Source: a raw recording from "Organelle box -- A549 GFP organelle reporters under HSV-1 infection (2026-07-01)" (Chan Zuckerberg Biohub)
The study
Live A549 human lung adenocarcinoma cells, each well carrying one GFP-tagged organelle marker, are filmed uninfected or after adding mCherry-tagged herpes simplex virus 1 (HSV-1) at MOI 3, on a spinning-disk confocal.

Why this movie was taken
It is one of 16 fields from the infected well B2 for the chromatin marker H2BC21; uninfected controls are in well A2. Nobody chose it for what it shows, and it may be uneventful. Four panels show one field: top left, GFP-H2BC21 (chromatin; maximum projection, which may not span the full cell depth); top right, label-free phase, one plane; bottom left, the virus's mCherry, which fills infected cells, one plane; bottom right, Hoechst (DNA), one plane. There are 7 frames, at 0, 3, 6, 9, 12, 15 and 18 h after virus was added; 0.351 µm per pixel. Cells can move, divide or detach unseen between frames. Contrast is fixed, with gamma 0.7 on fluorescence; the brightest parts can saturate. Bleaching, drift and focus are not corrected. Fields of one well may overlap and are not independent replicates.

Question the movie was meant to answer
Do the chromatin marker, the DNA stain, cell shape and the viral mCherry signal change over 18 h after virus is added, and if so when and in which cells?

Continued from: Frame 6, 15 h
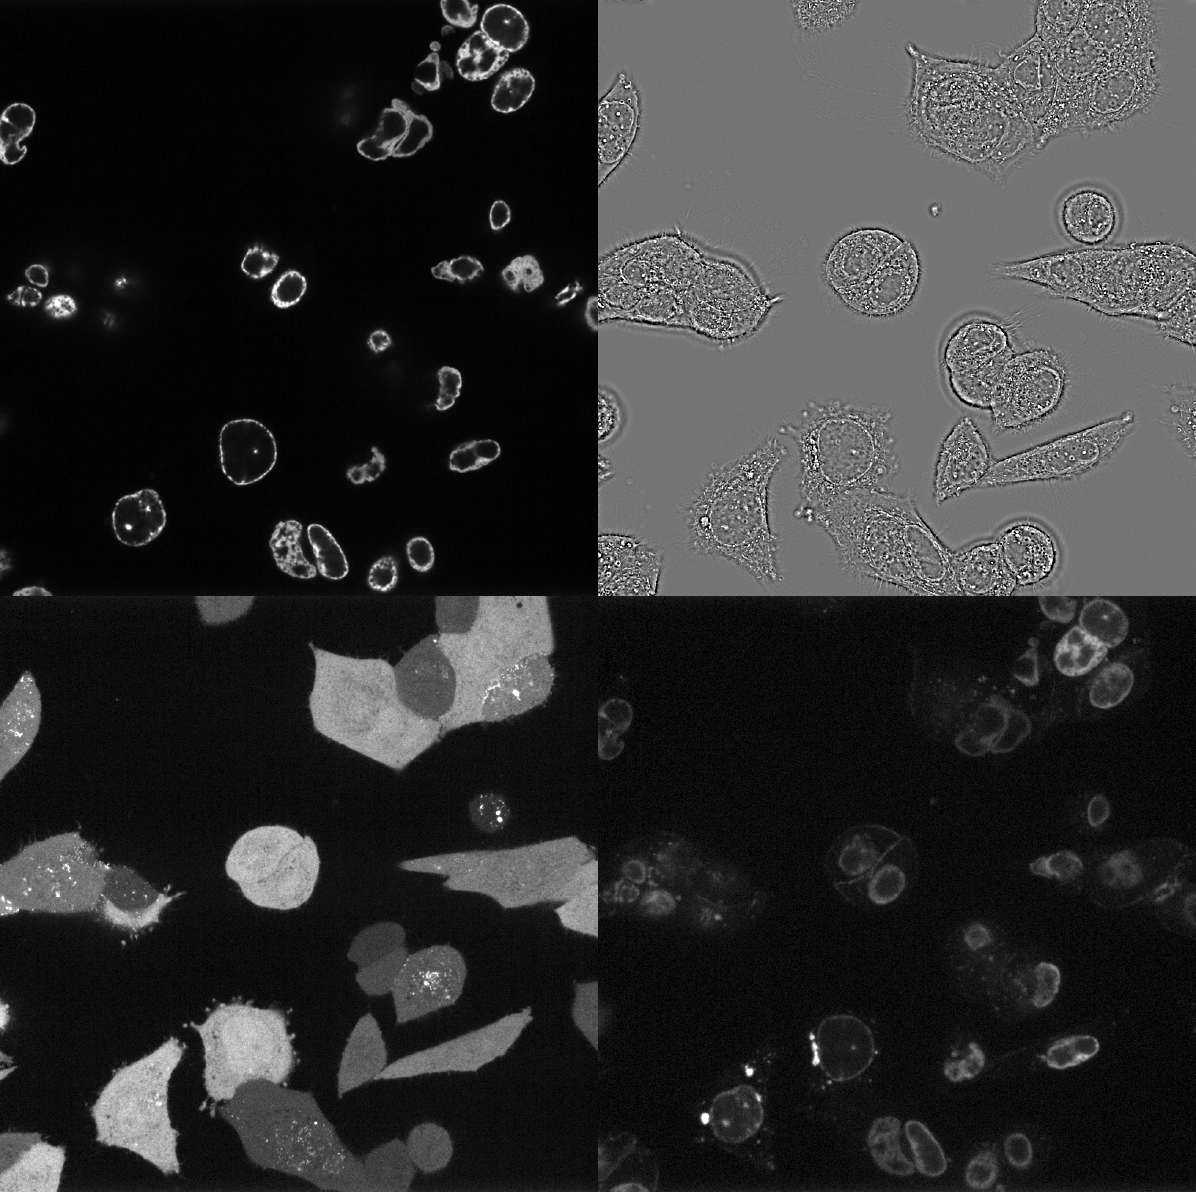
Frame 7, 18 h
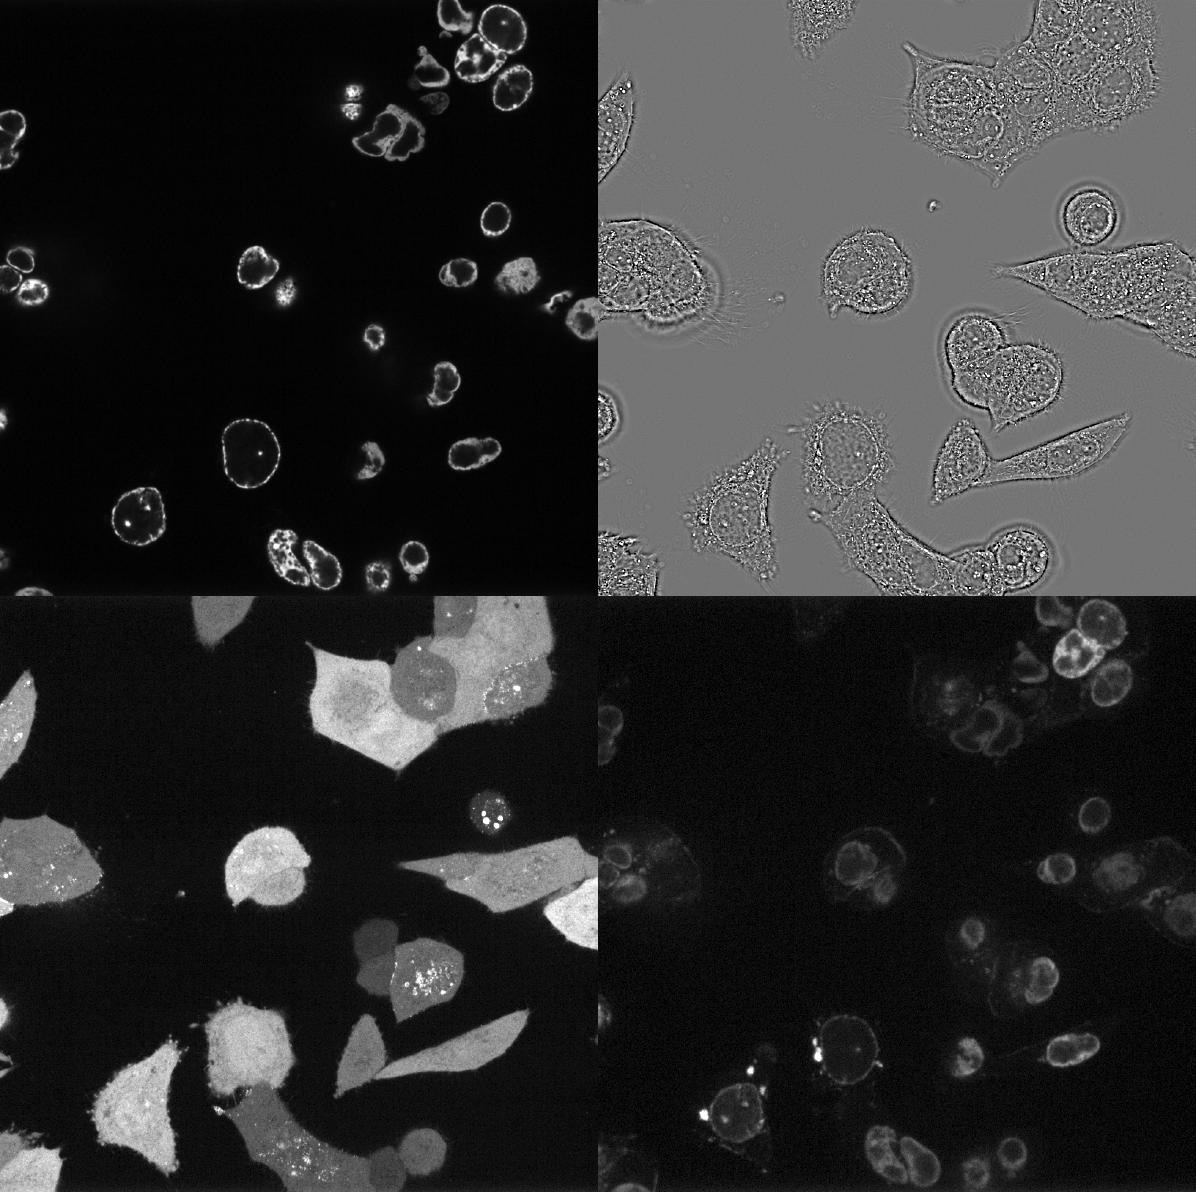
The infected cells are now mainly reorganising their cytoplasm and adhesions, because most early nuclei have little chromatin left to displace. The left island retracts into a rounded mass trailing fine fibres, consistent with failing adhesion. The dim cell and the bright wedge that formed its free end at 15 h are gone, along with their nuclei, so they detached or moved out of the imaged plane. The remaining body was already even at 15 h, so its lack of borders is no new evidence of fusion.

In the long cell at right, a border with the tip cell is visible again, because the body kept rising and is now about a third brighter while the tip barely changed. The two cytoplasms are therefore still separate. The cell at the adjoining corner also keeps brightening.

The small rounded cell and the cell with the indented nucleus carry larger mCherry bodies, perhaps merging endosomes or viral aggregates. The isolated apposed cells keep their border: one nucleus has opened a larger void. The other has gone from a ring to a small grainy profile as its cell's mCherry dims, so it is probably leaving the imaged depth, though condensation is possible. In the top cluster, a nucleus out of view since 6–9 h reappears as two compact, bright H2B clumps, either condensed chromatin or caps of a tall nucleus. The earliest cells retain bright mCherry and thin chromatin shells that have grown slightly again, so gross lysis is still not evident there.

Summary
HSV-1 delivers its genome to the nucleus, where, from other work, replication compartments grow and displace host chromatin (PMC6832731). At 0 h these A549 nuclei were evenly textured and mCherry was at background. By 3 h the lower-left triangular cell made faint mCherry, its H2B and Hoechst surrounded large voids, and its neighbour was just above background. By 6 h both were strongly positive, about half the nuclei lay in at least faintly positive cells, and cells and nuclei had contracted across the field. By 9 h most cells made mCherry and most nuclei had hollowed, probably as compartments merged; stragglers joined by 12 h. Neighbours kept different mCherry levels, so infection ran on separate clocks in each cell. From 12 to 18 h the two earliest nuclei kept swelling as thin shells, while cells rounded, blebbed or retracted and some mCherry puncta enlarged. The left island ended as a rounded mass with trailing fibres, after two cells at its free end left view. Fusion is not supported at the long cell, where the border returned, and is unproven in the island. The two earliest cells kept bright mCherry at 18 h, so gross lysis was not evident there.

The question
Yes: all four readouts change, and the movie answers when and where clearly at 3 h resolution. H2B moves to the rim in one clear cell at 3 h, in several at 6 h and in most at 9 h. Hoechst follows the same pattern, so DNA itself is displaced. Uninfected Hoechst also fades, by more than half over 18 h, so part of its dimming is not viral. mCherry appears at 3 h and spreads by 9–12 h; a few hollowed nuclei had little mCherry, and one positive cell kept a filled nucleus, so the order varies. Cell cover fell from about 66% to 49%, often before mCherry. Two uninfected A2 fields instead spread to over 90%, kept textured nuclei and stayed mCherry-negative, and another infected field contracted and hollowed similarly but later. This ties the changes to the infected well; early contraction could still partly reflect the inoculum.

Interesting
1. The two cells with prominent cytoplasmic Hoechst puncta at 0 h were the first to make mCherry, and by 15–18 h they carried fewer, larger bodies beside the nucleus. Lysosome-rich cells might be more permissive, or sparse cells favoured: in another cell line, cells with few neighbours more often began viral expression (PMC5676043). Confidence is low, with two cells; score puncta and local density before infection across fields, with a lysosomal marker.

2. From about 9 h, and clearly by 12–18 h, faint Hoechst outlines some cell edges and the border between the two apposed cells. This could be virions at surfaces and junctions, membrane-bound dye or channel crosstalk. The outline is fairly clear, its meaning uncertain; stain glycoprotein and capsid, and image without Hoechst.

3. Nuclear size diverges: the triangular cell's nucleus grows about 1.7-fold in profile and its neighbour's doubles by 18 h, while nuclei in the rounded centre-right and left-island cells become small. Compartment load, cell spreading or chromatin condensation could set this. Confidence is moderate, because depth matters; measure nuclear volumes in z-stacks with a lamin marker, with and without a viral polymerase inhibitor.

